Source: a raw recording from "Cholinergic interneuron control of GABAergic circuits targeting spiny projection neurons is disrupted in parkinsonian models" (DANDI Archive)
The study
Cholinergic interneurons release acetylcholine in the striatum, where it acts on GABAergic interneurons that regulate spiny projection neurons. The authors compare this circuit in healthy and parkinsonian mice.

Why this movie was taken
It is one of many repeated trials, from several fields, slices and mice, collected to compare electrically evoked acetylcholine release between control and Parkinson's-model animals. It was not chosen for what it shows. This is model mouse 2, slice 3, field 4, trial 2 (male C57BL/6; keywords include dopamine depletion), in a live 280 µm sagittal slice. Any drug in the bath is not stated in the caption. Two-photon imaging (920 nm) of GRAB-ACh3.0, a membrane sensor that brightens when it binds extracellular acetylcholine. Left: fluorescence, fixed contrast. Right: dF/F against the 3 s before the pulse, black -20%, white +150%. The field is a disc 50 µm across; corners and central dot are unscanned. 223 frames, about 0.05 s apart, 0 to 11.41 s. One electrical pulse is logged at 4.95 s, from a bipolar electrode outside the field. Frames are smoothed over time (1-2-1) and space; motion and bleaching are uncorrected; flicker is photon noise. No cells are labelled.

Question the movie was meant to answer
Does the sensor signal change around the electrical pulse, and if so when, where, by how much and for how long?

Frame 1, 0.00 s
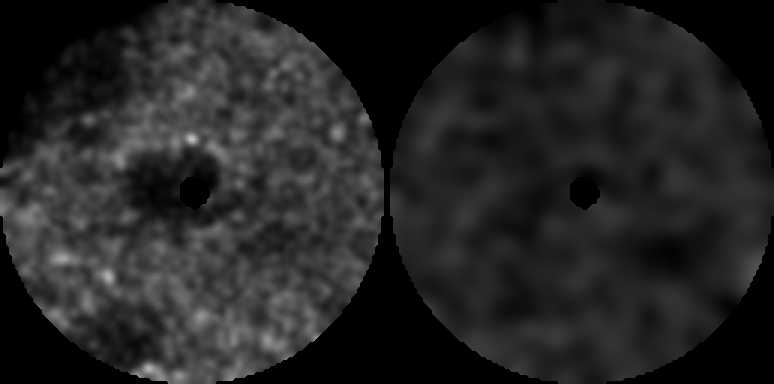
The striatal neuropil is at rest about five seconds before the pulse, and its acetylcholine sensor is near baseline: dF/F is close to zero across the field, with only weak mottling that photon noise can explain. Resting fluorescence does not mean acetylcholine is absent, because unbound GRAB-ACh3.0 is dimly fluorescent and cholinergic interneurons in slices often fire spontaneously; this frame cannot separate the two.

The sensor sits in the membranes of fine, densely packed processes, which give the grainy texture. The dark hollow at the centre, roughly 12 µm across, is probably a cell body whose interior lacks membrane sensor, its size fitting a spiny projection neuron. The larger dark area at the field's edge could be another soma, a vessel or an axon bundle.

From other work, cholinergic interneurons are only a few percent of striatal neurons, but their axons branch densely. They release acetylcholine onto muscarinic and nicotinic receptors, acetylcholinesterase quickly breaks it down, and dopamine acting on D2 receptors restrains their firing and release. The pulse should excite local cholinergic axons, so the sensor will report the balance of release, diffusion and breakdown in this Parkinson's-model tissue. One trial alone cannot show how dopamine loss alters that balance.

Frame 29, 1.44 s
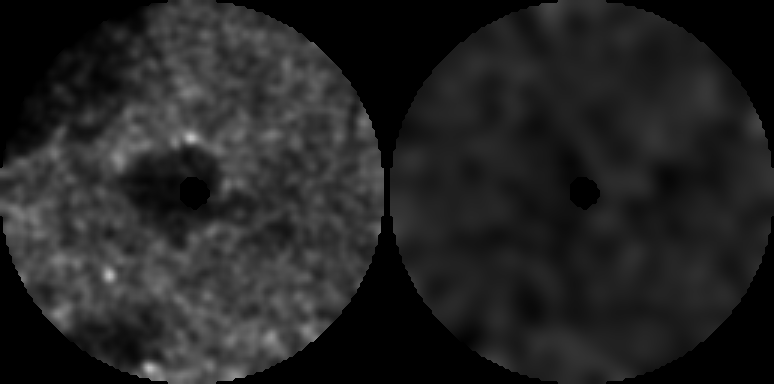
Acetylcholine around these processes shows no release event through the first 1.4 s: the only field-wide change in the sensor signal is a slow slide from about 3% to 1% above baseline, and the faint patches in dF/F change position from frame to frame, as photon noise would. So this stretch shows no spontaneous release event large enough to stand out, though brief, small or very local ones could be lost in the flicker.

A nearly steady signal fits either little release or continuous release balanced by acetylcholinesterase. In other slice work, cholinergic interneurons fire on their own at roughly 3-10 spikes per second (PMC8878708); unsynchronised release from their overlapping axons could blend into a constant tone that dF/F would hide within its baseline.

The probable soma and the larger dark area keep their places and outlines, supporting real sensor-poor structures in stable tissue. The slide, about 1-2% per second and shared across the neuropil, looks more like bleaching than a change in acetylcholine, and any later fall of this size should be read the same way.

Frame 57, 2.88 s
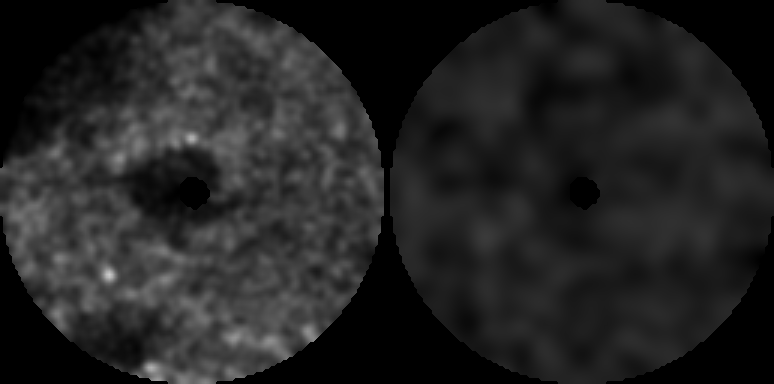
The neuropil still shows no acetylcholine event: between 1.44 and 2.88 s the sensor stays near its resting level everywhere, and the weak patches in dF/F form and vanish without recurring in one place or spreading. The compact bright spots beside the probable soma and deeper in the neuropil also persist without flaring, so they are probably sensor-rich membrane or autofluorescent material rather than release sites.

This longer quiet stretch makes a large, synchronised spontaneous release less likely, but it does not show that the cholinergic interneurons are silent. Synchrony matters because many axons releasing together can briefly outpace acetylcholinesterase, whereas scattered single-axon release is probably cleared before it builds up across the field. Much of this interval falls inside the window used as the dF/F baseline, so values near zero are partly built in; the absence of any lasting local rise is the more informative sign.

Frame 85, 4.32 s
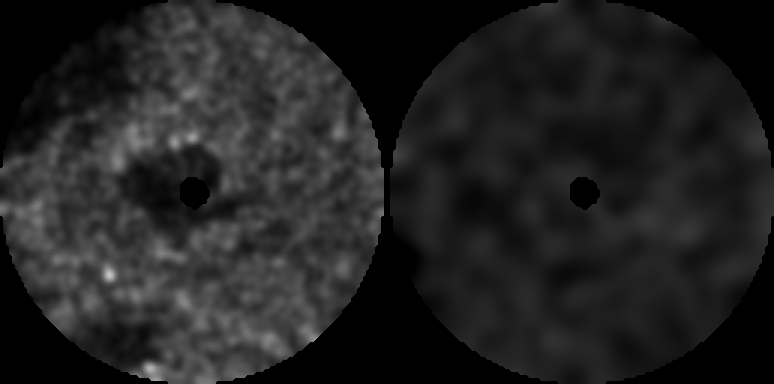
Acetylcholine rose briefly in one pocket of neuropil against the probable soma, while the rest of the field stayed at rest. The sensor is at baseline there until about 3.5 s, then reaches roughly 35% above it by 3.60 s over a patch about 14 by 9 µm. Over the next 0.15 s the patch stretches away from the soma to about 18 µm while its centre fades. Roughly half the excess remains at 3.85 s and little or none after 4.1 s. It is about twice as large as any other local fluctuation before the pulse, it appears in raw fluorescence, and the tissue holds still, which argues against noise and motion.

With no pulse yet, the likeliest source is spontaneous release from one or a few cholinergic axon branches, with diffusion and acetylcholinesterase keeping it local. The lengthening could be outward diffusion or slightly later release along a branch. The fade also includes the sensor's own unbinding, so it is not a direct clearance rate. One event cannot establish a release site or be linked to dopamine loss; weaker patches beside the unscanned centre are probably noise over dim tissue.

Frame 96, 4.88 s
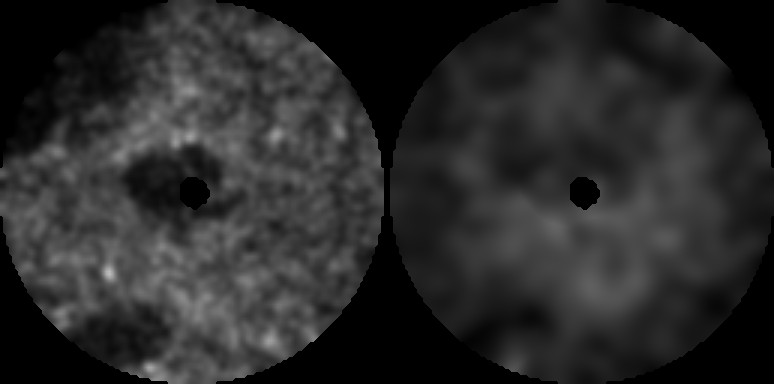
The cholinergic axons have probably not yet released when this scan is made, although the displayed sensor signal is already raised by roughly 10 to 35% over the inner part of the field. Each frame borrows a quarter of its signal from the next scan, which spans the logged pulse at 4.95 s. With that borrowing removed, this scan sits at the same resting level as at 4.78 and 4.83 s. No release ahead of the pulse or logging offset is therefore needed.

The borrowed signal is far broader than the earlier spontaneous pocket, covering tens of micrometres, so it foreshadows many axon branches acting nearly together rather than one or a few. The soma's upper interior and another rounded, sensor-poor area, perhaps a second cell body, show little of it.

The outer rim shows none, and the boundary follows the circular field rather than any tissue border. That fits scan order, with the rim already sampled before the pulse arrived, better than weaker release there. Smoothing and scan order together mean that this frame cannot give a latency.

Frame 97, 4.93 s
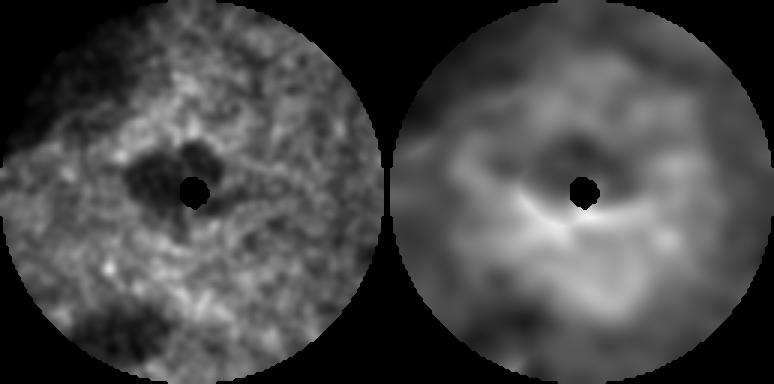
The pulse has now made many cholinergic axon branches release together, faster than acetylcholinesterase and diffusion can remove the acetylcholine. The sensor goes in one frame from about 10-35% to roughly 50-100% above baseline in the interior neuropil. The logged pulse falls within this scan, and with smoothing undone the interior jumps from rest to near its full response here, so most of the rise takes no more than about 50 ms.

The outer rim reaches only about 30%, which is what smoothing would borrow from the following scan; the rim itself was probably still at rest when sampled. The same centre-first pattern appears in other fields, including control mice, so it reflects scan order rather than release spreading outward.

The slice also shifts with the pulse, by roughly 0.6 µm in this frame, all parts together. That slides neuropil over one border of the probable soma and the soma over the opposite neuropil. The strip that exceeds 100% beside the soma lies on the first border and the weakest patch on the second, so much of their contrast is displacement over dim tissue rather than uneven release. The second probable cell body remains weak, as expected for a membrane sensor.

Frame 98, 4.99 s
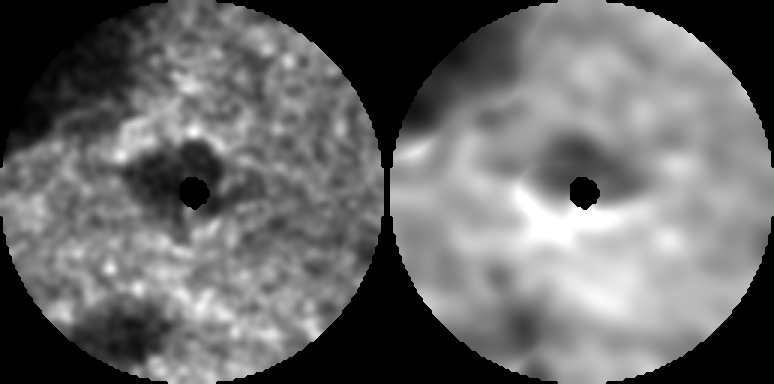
Acetylcholine now reaches sensors across the whole neuropil: most of the field stands at roughly 70-120% above baseline. In the interior the further climb comes mainly from the smoothing, because the unsmoothed response there was already near its maximum in the scan that spanned the pulse. The cholinergic burst was therefore probably brief, and GRAB-ACh3.0's own response time means that the high signal does not prove that release is continuing.

The outer rim has jumped from about 30% to 80-100%, nearly matching the interior. Its lag was thus timing of the scan, not weaker release.

The strip along one border of the probable soma passes the 150% display limit. The slice is now displaced by about 0.75 µm, which carries brighter neuropil onto that dim border; allowing for the shift removes more than half of the strip's excess, and dim baseline makes the remainder uncertain. The opposite border of the soma looks weak for the same reason. The second probable cell body responds about half as strongly as the neuropil, and the large dark edge area barely responds, so their membranes probably carry little sensor.

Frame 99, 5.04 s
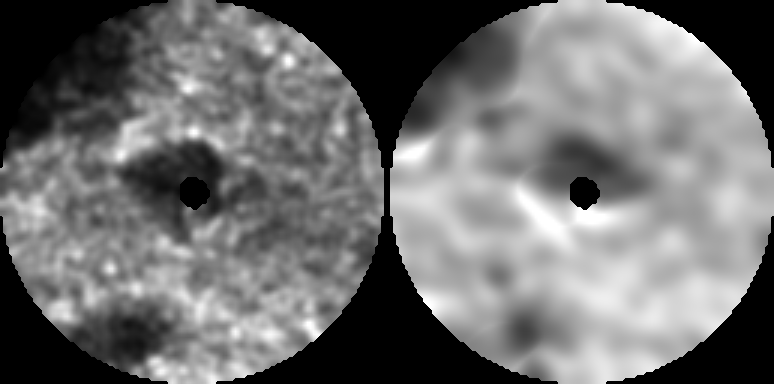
Acetylcholine signalling is at its peak in this neuropil: the field average reaches about 100% above baseline, with most of the interior holding at roughly 80-110%. The synchronised burst from cholinergic axons is probably over or nearly so, leaving acetylcholinesterase and diffusion to catch up. Bound sensor takes time to let go, so the plateau does not show that acetylcholine itself is still high.

The interior mean has just begun to slip, from about 98% to 92%, while the outer rim climbs to about 100-120%, slightly above the interior. The rim therefore releases acetylcholine at least as strongly. Scan order accounts for its later peak, so no inflow from outside the field is needed.

The slice stays displaced by about 0.75 µm. The bright strip on one border of the probable soma, the weak crescent on the opposite border and the bright sliver where neuropil meets the large dark area all sit where such a shift would put them, so none is good evidence of uneven release. The second cell body and edge area remain weak, as sensor-poor structures should.

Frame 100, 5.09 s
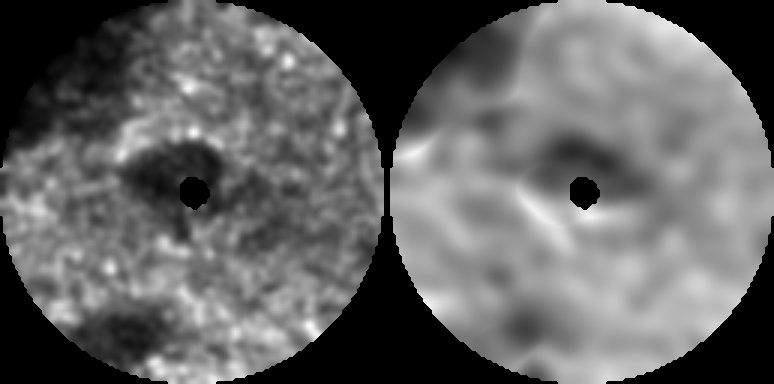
Acetylcholine signalling has passed its peak, and the neuropil is now losing signal rather than gaining it. Most of the interior slips from roughly 80-120% to about 70-100% above baseline in one frame, and the strip beside the probable soma drops below the display limit along most of its length. Because much of the field dims together, this is more than local flicker.

The axons' synchronised burst has therefore probably ended, so acetylcholinesterase and diffusion now exceed any remaining release. In other slice work, muscarinic autoreceptors and a pause in cholinergic firing can also limit further release, but this frame cannot show either.

The bright areas fade in place without spreading outward, which favours local clearance over a travelling wave. The fall is already gentler than the rise; since the sensor unbinds slowly, free acetylcholine may be dropping faster than its signal. The outer rim remains among the brighter regions, consistent with its later rise.

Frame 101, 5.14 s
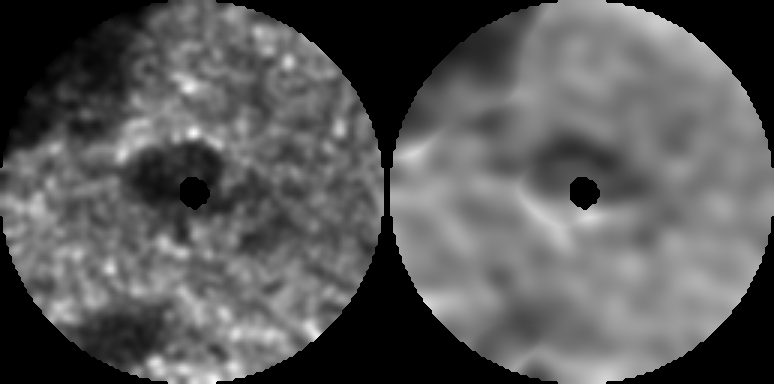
Acetylcholine is being cleared across the whole neuropil: sensor signal falls for a second frame, from roughly 70-100% to about 55-80% above baseline in most of the field. The outer rim dims too but stays among the brighter regions. A continued, field-wide fall confirms that the peak has passed. Bleaching is an unlikely cause, since before the pulse the signal slid by only about 1% per second.

Neighbouring patches dim together in place, with no moving front. This fits acetylcholinesterase acting throughout the tissue, probably aided by diffusion over short distances, better than transmitter draining toward one side. The sensor's unbinding probably slows the visible decline, so free acetylcholine may already be much lower, and any weak continuing release would be hidden.

The strip beside the probable soma drops to roughly 100-120%. Because the slice is still displaced by about 0.7 µm, the excess along that border owes more to neuropil shifted over dim tissue than to release that persists there.

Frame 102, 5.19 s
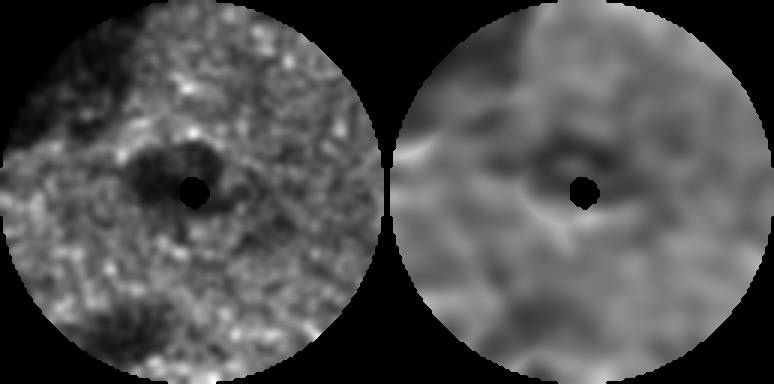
Acetylcholine clearance continues for a third frame, and the sensor has now lost more than two fifths of its peak response in about 0.15 s: most of the interior neuropil falls from roughly 55-75% to 45-60% above baseline. A drop this fast leaves little room for strong continued release, so cholinergic axons in this field are probably releasing far less than during the burst.

The speed also limits how far the sensor can mislead. Its unbinding must be at least this quick here, so the lag behind free acetylcholine is probably a few tenths of a second at most.

The strip beside the probable soma falls to about 80-90%, a loss roughly in proportion to its surroundings. Bright and dim interior neuropil therefore seem to share similar clearance. The strip's excess is largely the displaced soma border, since realigning the tissue brings it close to its neighbours. The second probable cell body and the soma's leading border stay weak, and signal remains well above rest elsewhere.

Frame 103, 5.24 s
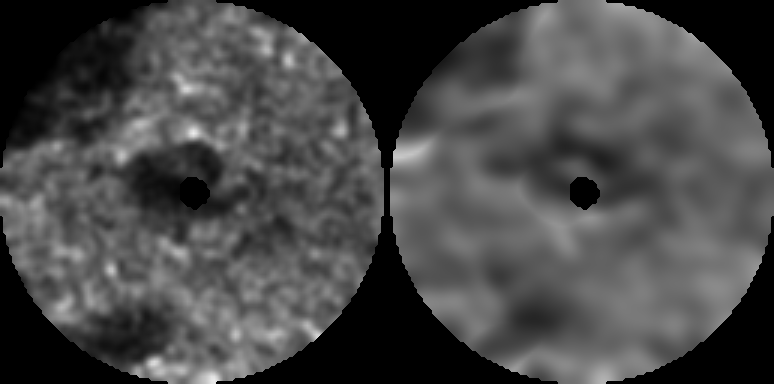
Acetylcholine clearance continues, and the fall looks roughly proportional to what remains: most of the interior neuropil drops from about 45-60% to 33-50% above baseline, with strongly and weakly responding parts losing similar fractions. The outer rim is higher, near 55%, and has fallen a little more slowly since its peak. Shared fractional loss is expected if acetylcholinesterase works well below saturation, so that more transmitter is broken down where more is present. Sensor unbinding would give a similar pattern. In other striatal slices an acetylcholinesterase inhibitor prolongs the same sensor's response to one pulse (PMC13449880), so hydrolysis probably sets part of the pace here too.

No patch of neuropil re-brightens enough to suggest a second volley from the cholinergic axons, although weak asynchronous release could be hidden within the decay. A small bright sliver where the neuropil meets the large dark area fades little. The tissue there is still displaced by about 0.65 µm toward the dark side, so shifted neuropil over a dim baseline is likelier than persistent release. Most neuropil remains well above rest, so recovery is incomplete about 0.3 s after the pulse.

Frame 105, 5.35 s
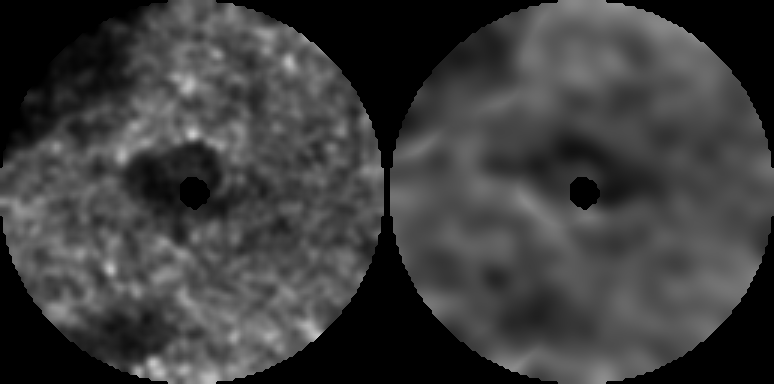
Acetylcholine signalling keeps winding down but with smaller steps: over 0.1 s most of the interior neuropil falls from about 33-50% to roughly 22-35% above baseline. That is close to the fractional loss per frame seen just before, so the slower fall needs no renewed release. It fits acetylcholinesterase and diffusion removing a shrinking pool, or the sensor unbinding at a fixed rate, with a time constant of about 0.25 s in the interior and slightly longer toward the rim.

The sliver beside the large dark area has now dropped by about half, making persistent release there still less likely. The strip along the probable soma remains near 50% and is fading more slowly than before. The slice is still displaced by roughly 0.6 µm and relaxing slowly, and with the tissue realigned the strip differs little from its surroundings, so lingering acetylcholine is not needed.

Only the soma's leading border is near rest, where the shift lays dim soma over former neuropil. The rest of the soma and the second cell body still show about 25% above a very dim baseline, probably neuropil signal blurred in. The neuropil has not yet recovered.

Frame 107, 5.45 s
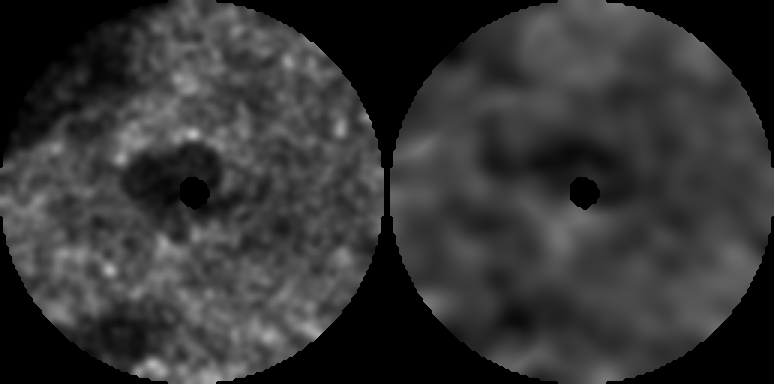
Acetylcholine signalling is returning toward rest across the neuropil: over 0.1 s most of the field falls from about 25-40% to roughly 15-30% above baseline. Half a second after the pulse, most of the peak response is gone. The decline continues without a plateau or rebound, so the cholinergic axons show no sign of a second synchronised release, and acetylcholinesterase, diffusion and sensor unbinding can account for the fall.

The strip along the probable soma drops to about 30-45% and largely blends into its surroundings, as expected if its excess came from the displaced soma border and is shrinking with the response and the shift. A modest patch beside the unscanned centre remains brighter, but its dim baseline makes noise a likely cause.

The neuropil toward the outer rim still holds slightly more signal, near 30%, because its response was somewhat larger and is decaying a little more slowly. The soma's leading border is at about rest, but the rest of the soma and the second cell body have fallen only to roughly the level of the interior neuropil. Their absolute change is small, so most of the remaining signal is in the neuropil.

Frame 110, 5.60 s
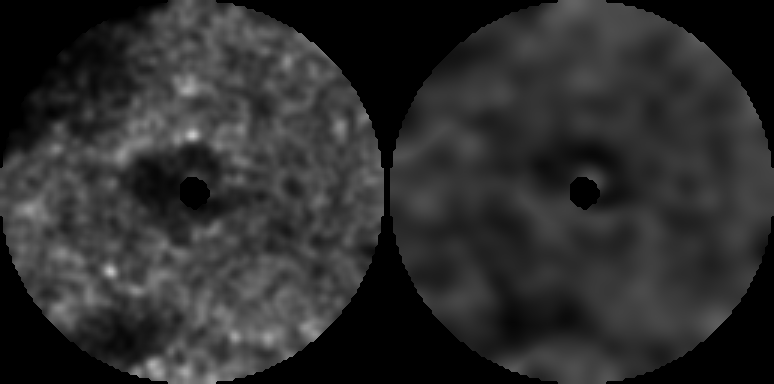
Acetylcholine signalling is in the late tail of its recovery: over 0.15 s most of the neuropil slips from roughly 15-30% to 7-20% above baseline, without a rebound. The loss is small in absolute terms but still about 40% of what remained, near the pace of the previous few tenths of a second. Acetylcholinesterase, diffusion and sensor unbinding therefore still suffice to explain it, and the cholinergic axons need not be releasing more.

The response is also evening out. The patch beside the unscanned centre fades into its surroundings, supporting noise or a local leftover over sustained release, though the rim, near 19%, still exceeds the interior, near 10%. A tiny spot now brightens at the centre's edge within the probable soma, where baseline is dim and membrane sensor scarce, so noise is likelier than release.

The soma's leading border sits slightly below rest, which the remaining displacement of about 0.5 µm explains without a local loss of acetylcholine. The second probable cell body is at rest. The neuropil remains above it, so recovery is incomplete 0.65 s after the pulse.

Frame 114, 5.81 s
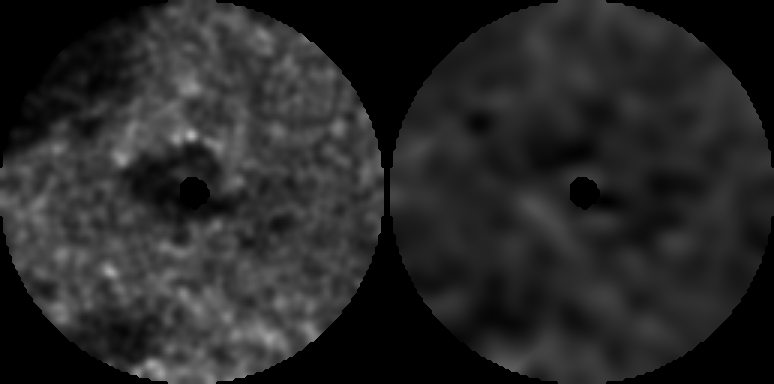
Acetylcholine signalling has almost returned to its pre-pulse level: over 0.2 s most of the neuropil falls from roughly 7-20% to 0-10% above baseline, and the remaining signal is now hard to tell from flicker. Losing more than half of what was left fits the earlier time constant of 0.25-0.3 s, so clearance and sensor unbinding still suffice, with no sign of another synchronised release.

The spot at the centre's edge fades by 5.71 s, supporting noise. A faint streak, about 15% above its surroundings, stands out along one border of the probable soma through the last few frames, with a dark patch on the opposite border. The slice is still displaced by about 0.5 µm, and realigning it removes the streak, so shifted soma edges explain this pair better than leftover or new acetylcholine.

Other small patches dip below baseline, mainly in or near sensor-poor areas. A pause in cholinergic firing could lower resting acetylcholine, but that should dim the neuropil broadly, and no field-wide undershoot is visible yet.

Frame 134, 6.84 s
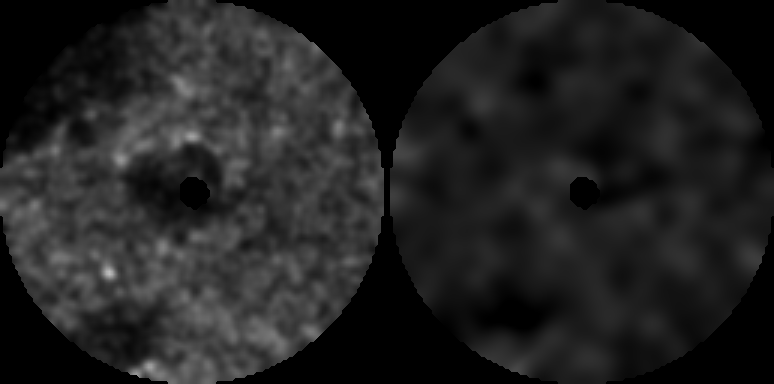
Acetylcholine signalling is back at its pre-pulse level, within the flicker, about 1.5 s after the pulse. The neuropil average crosses zero by roughly 6.3 s and joins the slow downward trend seen before the pulse by about 6.4 to 6.5 s; it is about 2% below baseline at 6.84 s. The cholinergic axons show no second field-wide release, so one synchronised burst followed by clearance and sensor unbinding accounts for the response.

The faint streak beside the probable soma comes and goes, weakly, until 6.68 s and has no clear excess at 6.84 s. It fades as the slice relaxes from about 0.45 µm of displacement to 0.2 µm, and it is absent once the tissue is realigned, so small local release is not needed.

Dips below baseline recur mainly at the soma's opposite border and in the second probable cell body, where the same movement and dim baselines matter most. The neuropil's small deficit is what the pre-pulse slide predicts, so no undershoot from a firing pause is shown, though a very small one is not excluded.

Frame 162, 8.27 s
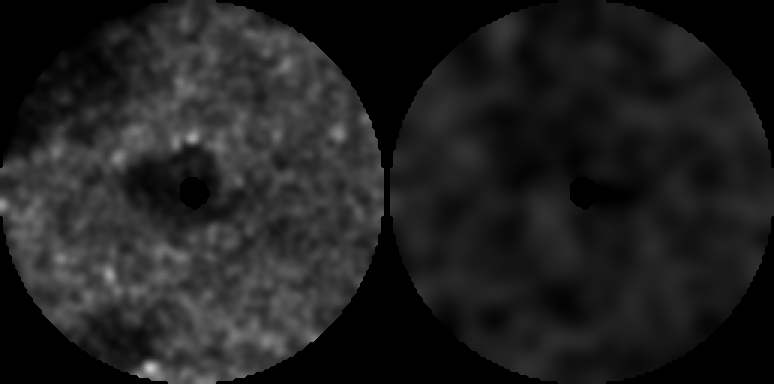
Acetylcholine signalling stays at rest from 6.84 to 8.27 s: the sensor sits about 2 to 4% below its pre-pulse level, and only faint, shifting mottling crosses the neuropil. Neither a second field-wide release nor a local event like the one before the pulse stands out. The earlier faint streak does not return in any lasting way, as the slice has now relaxed to within about 0.1 µm of its starting place.

A dip next to the unscanned centre, at the edge of the probable soma, appears at 6.84 s, is largely gone in between and returns at 8.27 s. Residual displacement may contribute at first, but by 8.27 s noise over sparse membrane explains it better, and a local loss of acetylcholine is not needed.

The field-wide deficit deepens by about 1% over this interval, continuing the slide that was already present before the pulse. Bleaching explains that directly. A typical pause in cholinergic firing lasts a few hundred milliseconds in other work, sometimes up to a second (PMC8878708), so it would have recovered by now.

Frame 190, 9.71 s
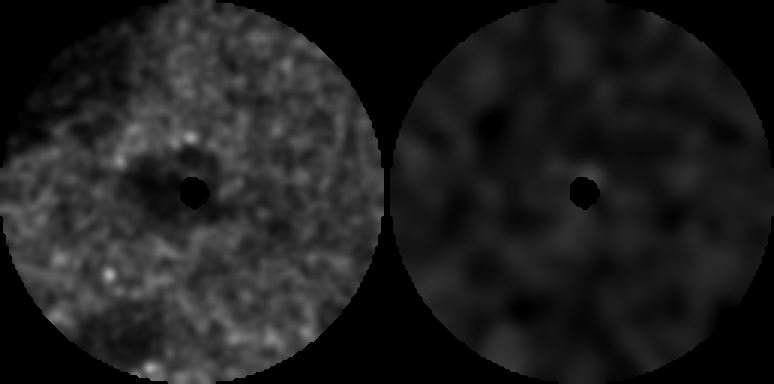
Acetylcholine signalling stays at rest from 8.27 to 9.71 s, nearly five seconds after the pulse, with the sensor now about 3 to 5% below its pre-pulse level across the neuropil. The cholinergic axons produce no visible late rebound or second synchronised release. Scattered spontaneous firing could continue unseen if acetylcholinesterase clears each small release before it builds up.

The dip beside the unscanned centre is largely gone by 8.53 s, and faint bright spots appear at different points on that edge at 9.46 and 9.71 s. Such changes over sparse membrane fit noise better than release. A small dip where the neuropil meets the large dark area recurs at 8.74, 8.99 and 9.71 s. The tissue as a whole is now back in place to within 0.1 µm, so noise over a dim border is likelier there than local acetylcholine loss.

The deficit keeps deepening, by 1 to 2% over this interval, at much the same slow rate as before the pulse and in the rim and interior alike. That steady course fits bleaching rather than a brief firing pause, which would recover.

